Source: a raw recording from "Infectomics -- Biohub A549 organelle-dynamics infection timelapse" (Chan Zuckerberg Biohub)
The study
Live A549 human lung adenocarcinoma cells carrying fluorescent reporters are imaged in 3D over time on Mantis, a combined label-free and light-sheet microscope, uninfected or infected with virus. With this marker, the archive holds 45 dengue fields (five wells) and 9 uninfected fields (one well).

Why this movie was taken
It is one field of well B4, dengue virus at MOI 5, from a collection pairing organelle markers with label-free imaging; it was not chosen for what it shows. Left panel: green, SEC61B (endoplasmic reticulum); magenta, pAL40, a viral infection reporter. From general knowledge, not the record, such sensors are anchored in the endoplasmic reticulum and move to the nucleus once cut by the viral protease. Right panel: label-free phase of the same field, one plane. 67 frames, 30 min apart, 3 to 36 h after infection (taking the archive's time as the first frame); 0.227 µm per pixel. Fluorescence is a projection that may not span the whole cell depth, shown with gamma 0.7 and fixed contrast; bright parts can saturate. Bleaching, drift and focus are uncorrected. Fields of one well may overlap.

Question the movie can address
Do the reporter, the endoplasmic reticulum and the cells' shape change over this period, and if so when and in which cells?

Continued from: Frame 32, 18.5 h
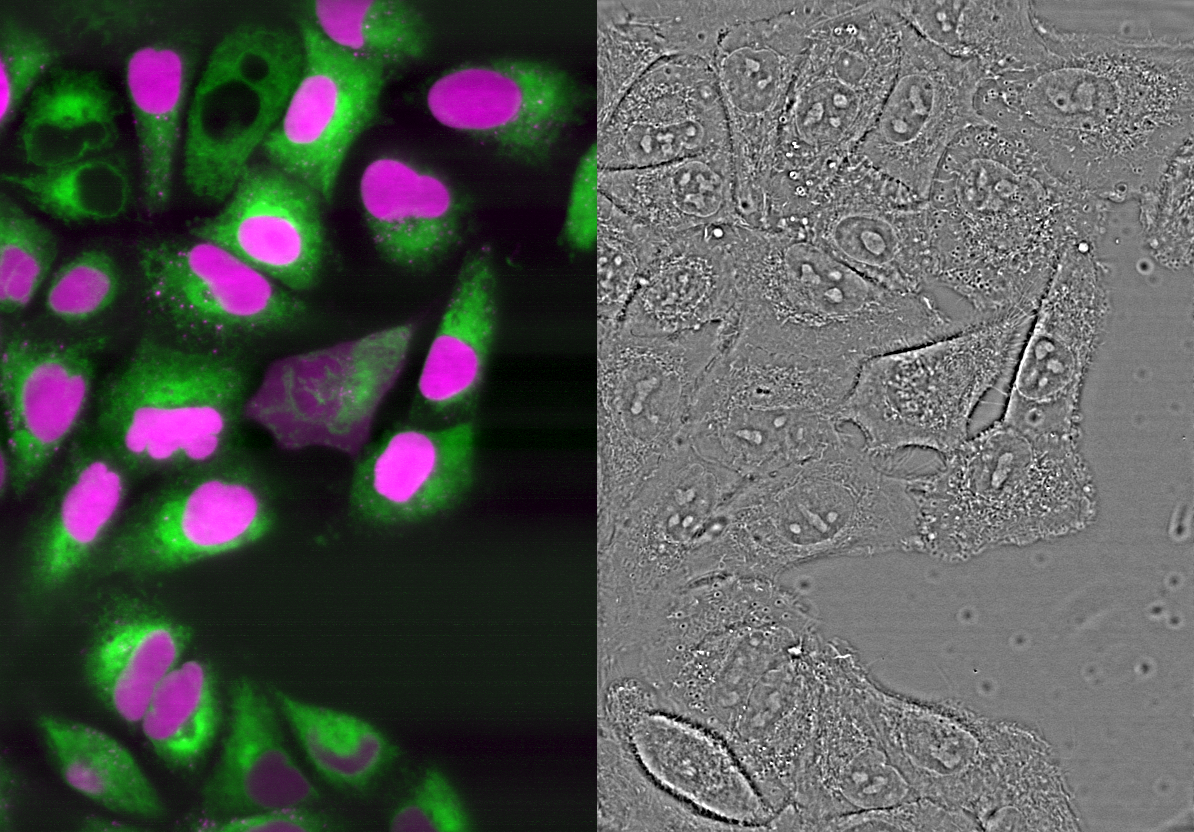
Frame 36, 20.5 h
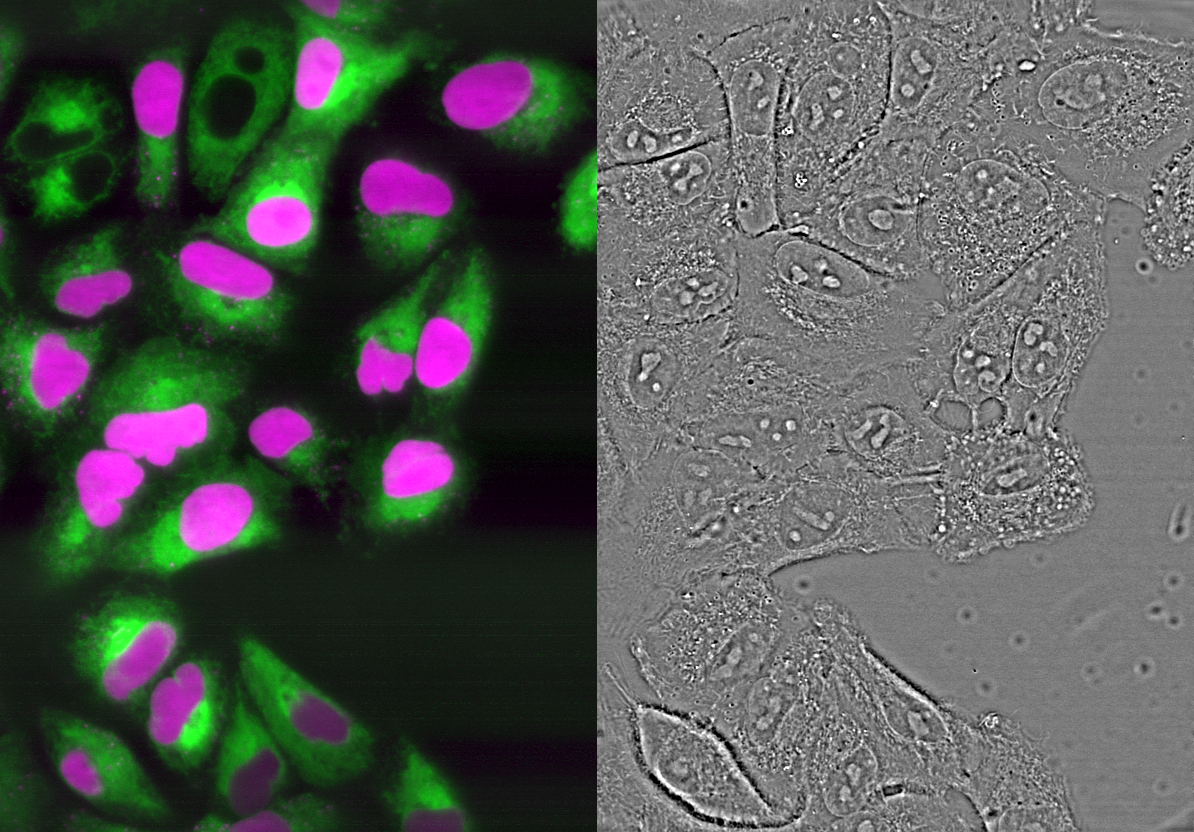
The mitotic cell right of centre divides, confirming it was not dying and that its freed pAL40 can be gathered back into nuclei quickly. A furrow pinches it at 19 h with pAL40 still throughout both halves. By 19.5 h both daughters have reporter-filled nuclei, as expected of rapid import once the envelope reseals. SEC61B-rich ER had lain toward one end before cleavage, and that daughter keeps visibly more of it; its nucleus becomes lobed by 20.5 h.

In the flagged lower cell, the nucleus loses its curve and becomes oval as the cell lengthens toward the gap. The SEC61B pocket was therefore probably shape-related and reversible, which weakens my suggestion of a viral effect. The thick lens-shaped cell's pAL40 patch grows into a distinct nucleus, supporting late cleavage there, though much of its cytoplasm is still SEC61B-rich.

The pAL40-poor sisters retain their ER caps about four hours after division, so such caps may outlast mitotic recovery and are not specific evidence of dengue.

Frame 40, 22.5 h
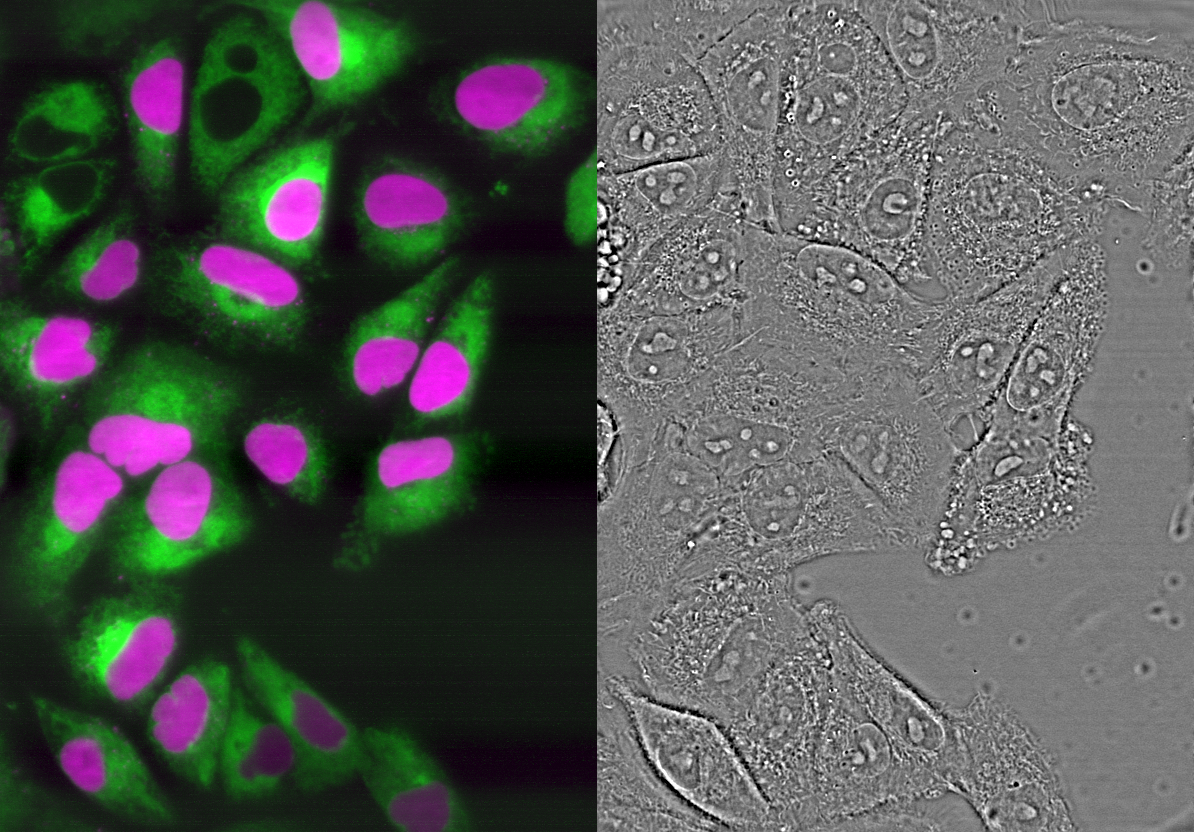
No cell divides here; the main change is at the free edge, where the rightmost central cell, its nucleus filled with pAL40, contracts and remodels its cortex. By 21.0 h its margins draw in, and by 22.0 h they carry many round beads in phase. By 22.5 h a beaded, SEC61B-containing protrusion reaches into the gap. Its nucleus folds and flattens but keeps pAL40, so the envelope seems intact and mitosis is unlikely. Bleb-driven movement or early virus-related stress would both fit, so this one is worth following.

Nuclear accumulation has stopped in most cells: many central nuclei dim together, some by about a fifth, without reporter returning to their cytoplasm. Falling reporter supply or turnover would explain this, unless focus or illumination changed. Against that trend the lens-shaped cell's nucleus holds and that of the cell above it brightens, so cleavage probably continues late there, while three nuclei to their right stay dim.

The triangular daughter pulls back its tail and SEC61B concentrates around its nucleus, as expected if a narrowing cell crowds its ER. A lower neighbour's ER cap fades while its nucleus stays pAL40-positive, so these caps can reverse. The recently divided cell's lobed nucleus smooths out, consistent with post-mitotic recovery.

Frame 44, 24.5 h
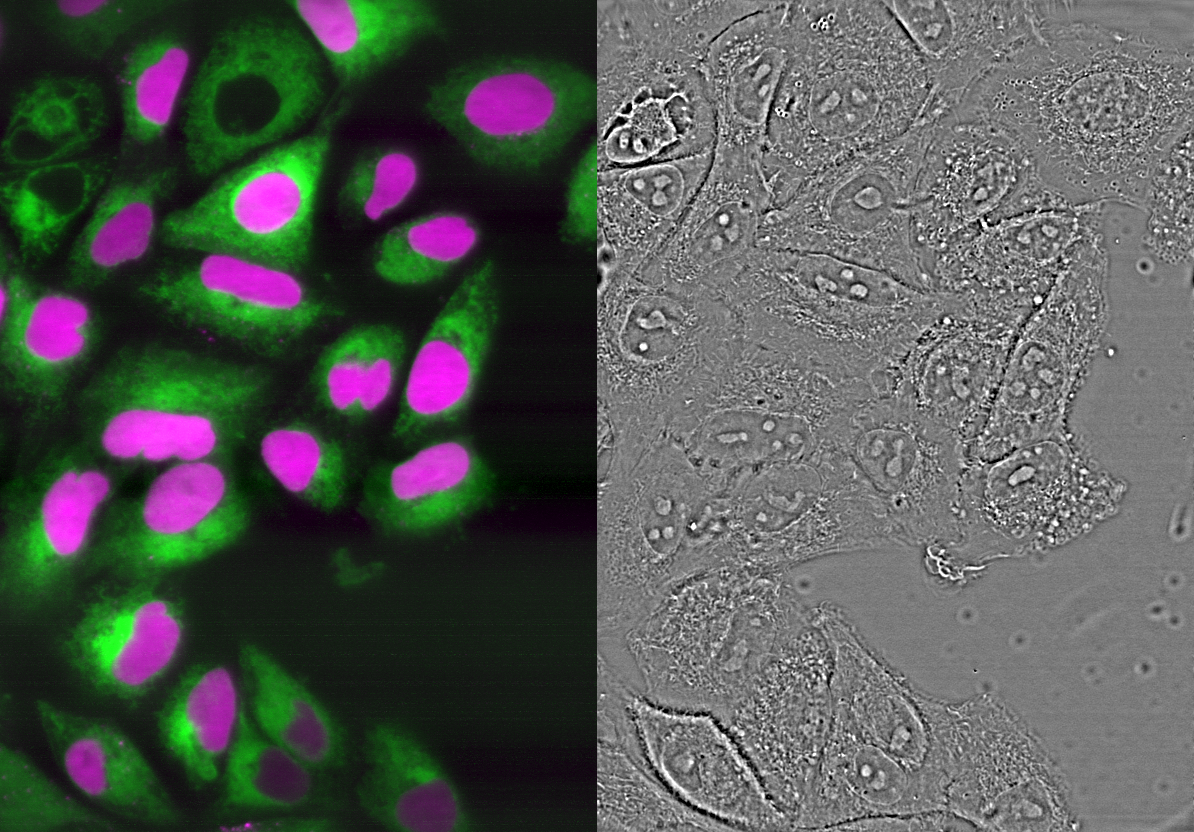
Another infected cell divides quickly, while a possible new stress response appears in a pAL40-poor sister. The upper-right reporter-positive cell rounds by 23.0 h and releases pAL40 throughout its cytoplasm while SEC61B stays more confined. It pinches at 23.5 h, and by 24.0 h both daughters hold pAL40 in their nuclei, again pointing to rapid re-import. One inherits visibly more ER.

The upper pAL40-poor sister develops large vacuoles around its nucleus from 23.0 h, with SEC61B running in strands between them. Swollen endosomes crowding the ER, or dilated ER itself, could explain this; without usable reporter, dengue cannot be assigned as the cause.

The lobed nucleus I called recovering, in the left cell of the narrow pair at the free edge, becomes deeply notched by 23.5 h beneath an ER-rich pocket, so its smoothing was temporary.

The blebbing edge cell shifts its beads around its margin and its nucleus fills out, favouring dynamic cortical remodelling over death. Dim lower nuclei change little.

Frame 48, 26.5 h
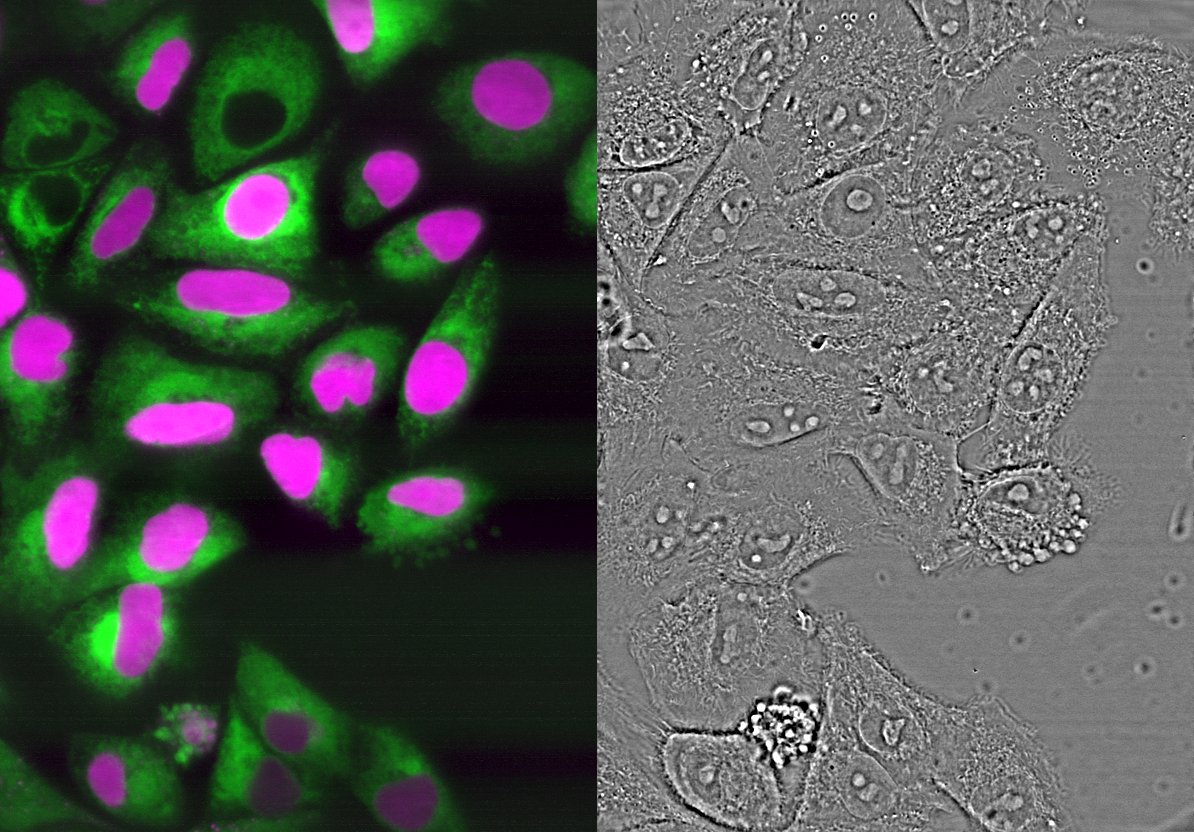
A reporter-positive cell now dies, the first clear death here. The cell beside the lens-shaped one is still spread at 25.5 h, though its nucleus has narrowed; by 26.0 h it has collapsed into a cluster of blebs. SEC61B breaks into fragments among them around a small pAL40-positive remnant, which fades by 26.5 h, perhaps as the membrane leaks. This fits apoptosis, possibly driven by dengue, but one death cannot establish the cause. Central cells with brighter nuclei survive, so nuclear pAL40 level alone does not predict death.

The blebbing edge cell retracts its protrusion by 25.5 h, then draws in under large SEC61B-containing blebs. Its nucleus flattens but keeps pAL40, so it may still be alive, yet my preference for simple cortical remodelling now looks less secure.

The pAL40-poor sister's vacuoles shrink from 25.0 h and its ER fills in, so that stress was reversible. The lens-shaped cell shortens and broadens, and its three dim-nucleus neighbours change little.

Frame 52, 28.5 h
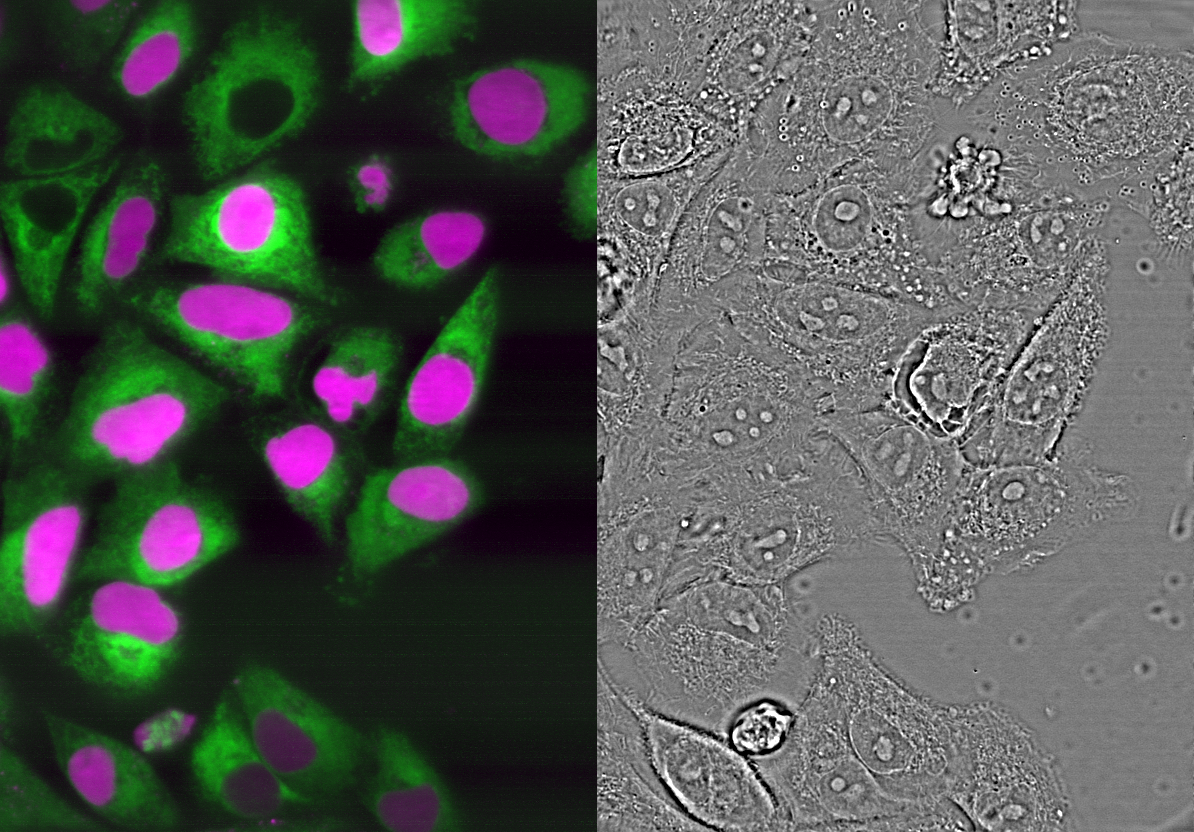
A second infected cell dies while another recovers from vigorous blebbing, so blebbing alone does not foretell death. The upper, ER-poorer cell of the upper-right pair, probably a daughter of the 23.5 h division, is still spread with an intact pAL40-filled nucleus at 28.0 h. By 28.5 h it is a cluster of blebs around small pAL40-positive fragments, with almost no SEC61B left, most consistent with apoptosis. Its neighbour survives. The blebbing edge cell respreads from 27.0 h and its nucleus fills out, so my growing doubt about cortical remodelling was misplaced.

The deeply notched cell is now the most stressed: vacuoles ring its margin by 27.5 h and seem to merge into large crescents by 28.5 h, while its nucleus becomes more lobed and keeps pAL40. Swollen, fusing endosomes would fit, possibly pressing on the nucleus. The pAL40-poor upper sister also vacuolates again, then partly recovers, so vacuolation is not tied to detected cleavage.

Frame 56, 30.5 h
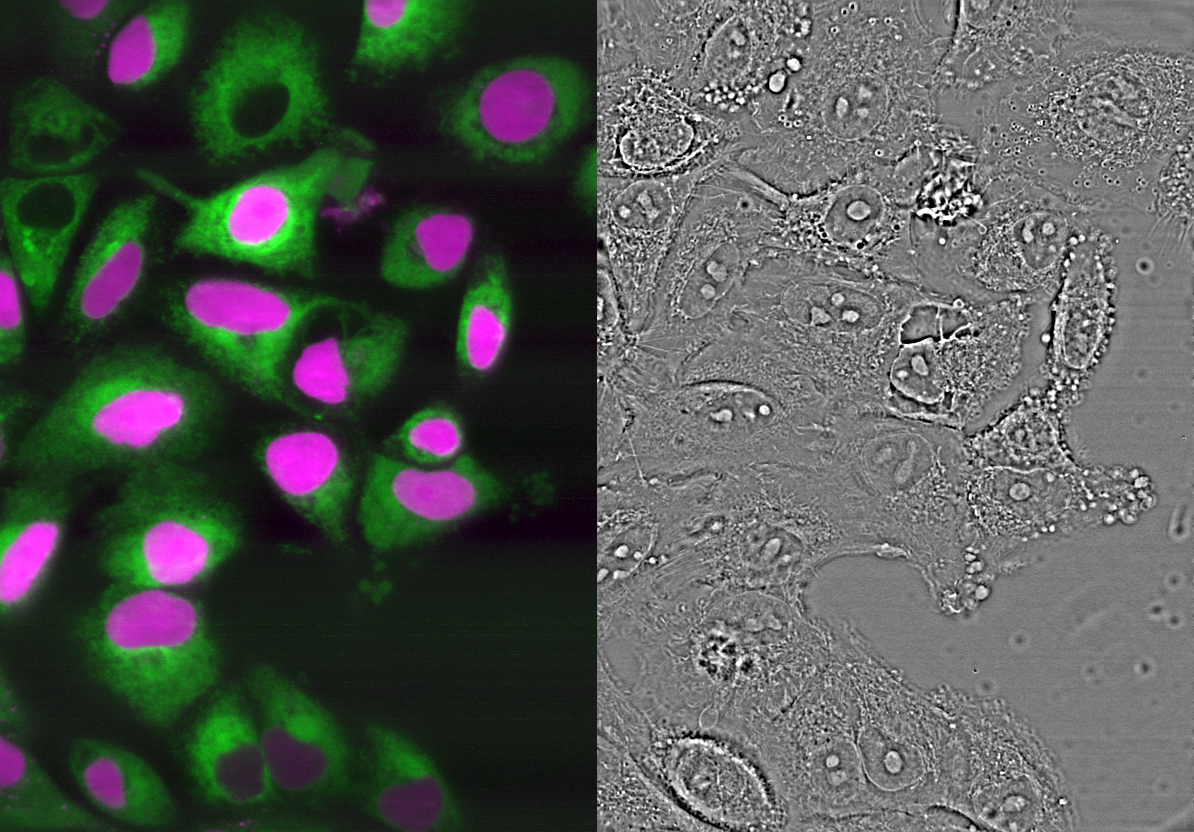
The free-edge cell right of the notched one divides, showing that cells with strong protease signal still cycle at about 30 h. By 29.5 h its nuclear pAL40 has spread through the cell, while SEC61B-labelled ER folds around the central zone. It is pinched in two at 30.0 h, and by 30.5 h both daughters have pAL40-filled nuclei in a SEC61B rim, again pointing to rapid import after envelope re-formation.

The notched cell survives. Its crescents give way by 30.5 h to one large vacuolar space crossed by fine SEC61B strands, as the cell spreads and its nucleus loses its lobes. That supports vacuoles deforming the nucleus.

Neighbours may be clearing the dead. The lower corpse loses its fluorescence and by 30.0 h lies over the ER-capped cell above, whose cap disperses; the brightest-ER cell extends a flat SEC61B-containing sheet to the upper corpse. Engulfment is possible, but contact alone would look similar. The edge cell blebs again, and the three dim nuclei stay dim.

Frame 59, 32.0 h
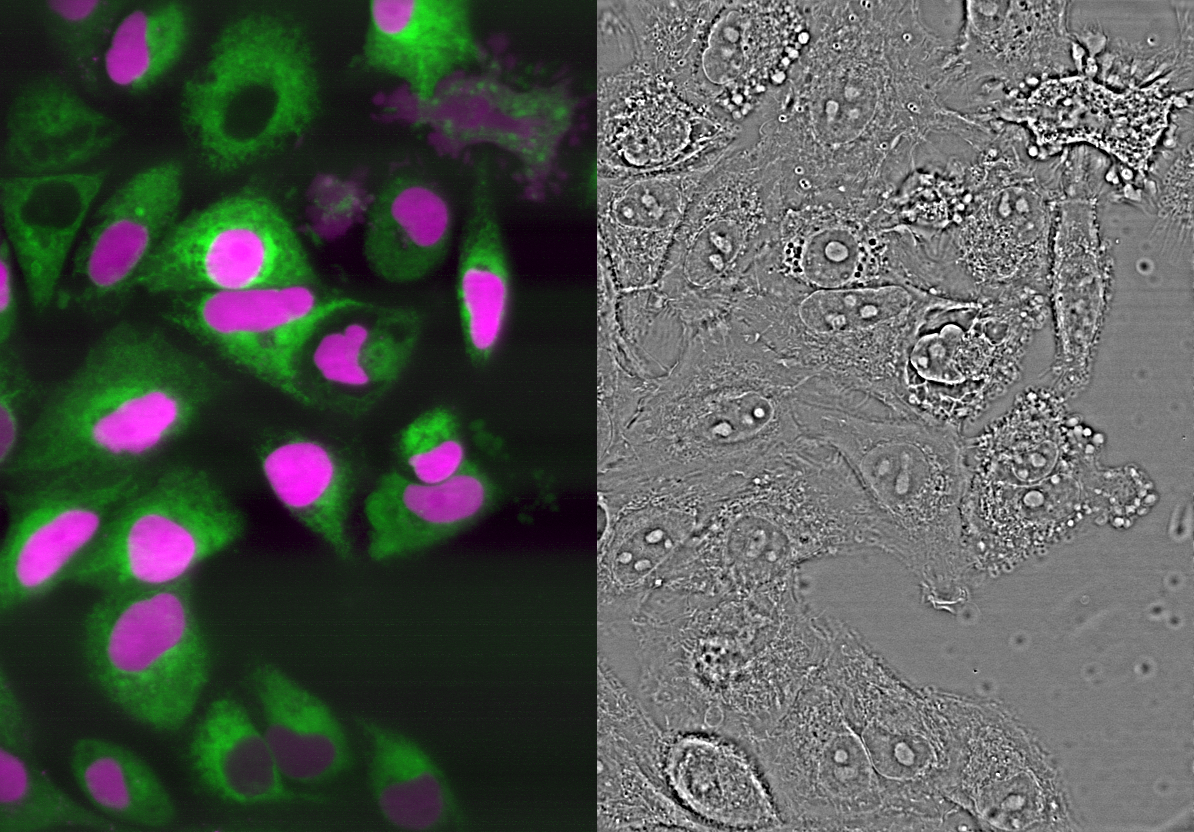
The large, flat upper-right cell dismantles its nucleus and rounds up, in what looks like an abnormal mitosis rather than a clear death. It holds pAL40 in an intact nucleus at 30.5 h. By 31.0 h the reporter has spread to the margin around granular SEC61B, as at earlier mitotic entries. By 31.5 h the cell is rounded on retraction fibres, and its ER lies in coarse round bodies around a central clear zone, unlike the confined ER of earlier mitoses. By 32.0 h it has drawn out into an elongated, blebbing body that still holds pAL40 throughout. Orderly rounding and kept reporter favour mitosis with violent cortical blebbing; death during mitosis remains possible. The coarse ER suggests stress, but dengue as its cause is unproven.

The notched cell's recovery was brief: its nucleus indents again from 31.0 h around a SEC61B-containing pocket, so vacuole pressure alone may not explain the shape. The brightest-ER cell withdraws its sheet by 31.0 h and leaves the upper corpse behind, arguing against engulfment there. The lower corpse's granular remains stay beside the nucleus of the cell above and move with it, which favours engulfment. The lower new daughter gathers ER into a cap on the side facing its sister, so these caps have no fixed orientation. The three dim nuclei remain dim.

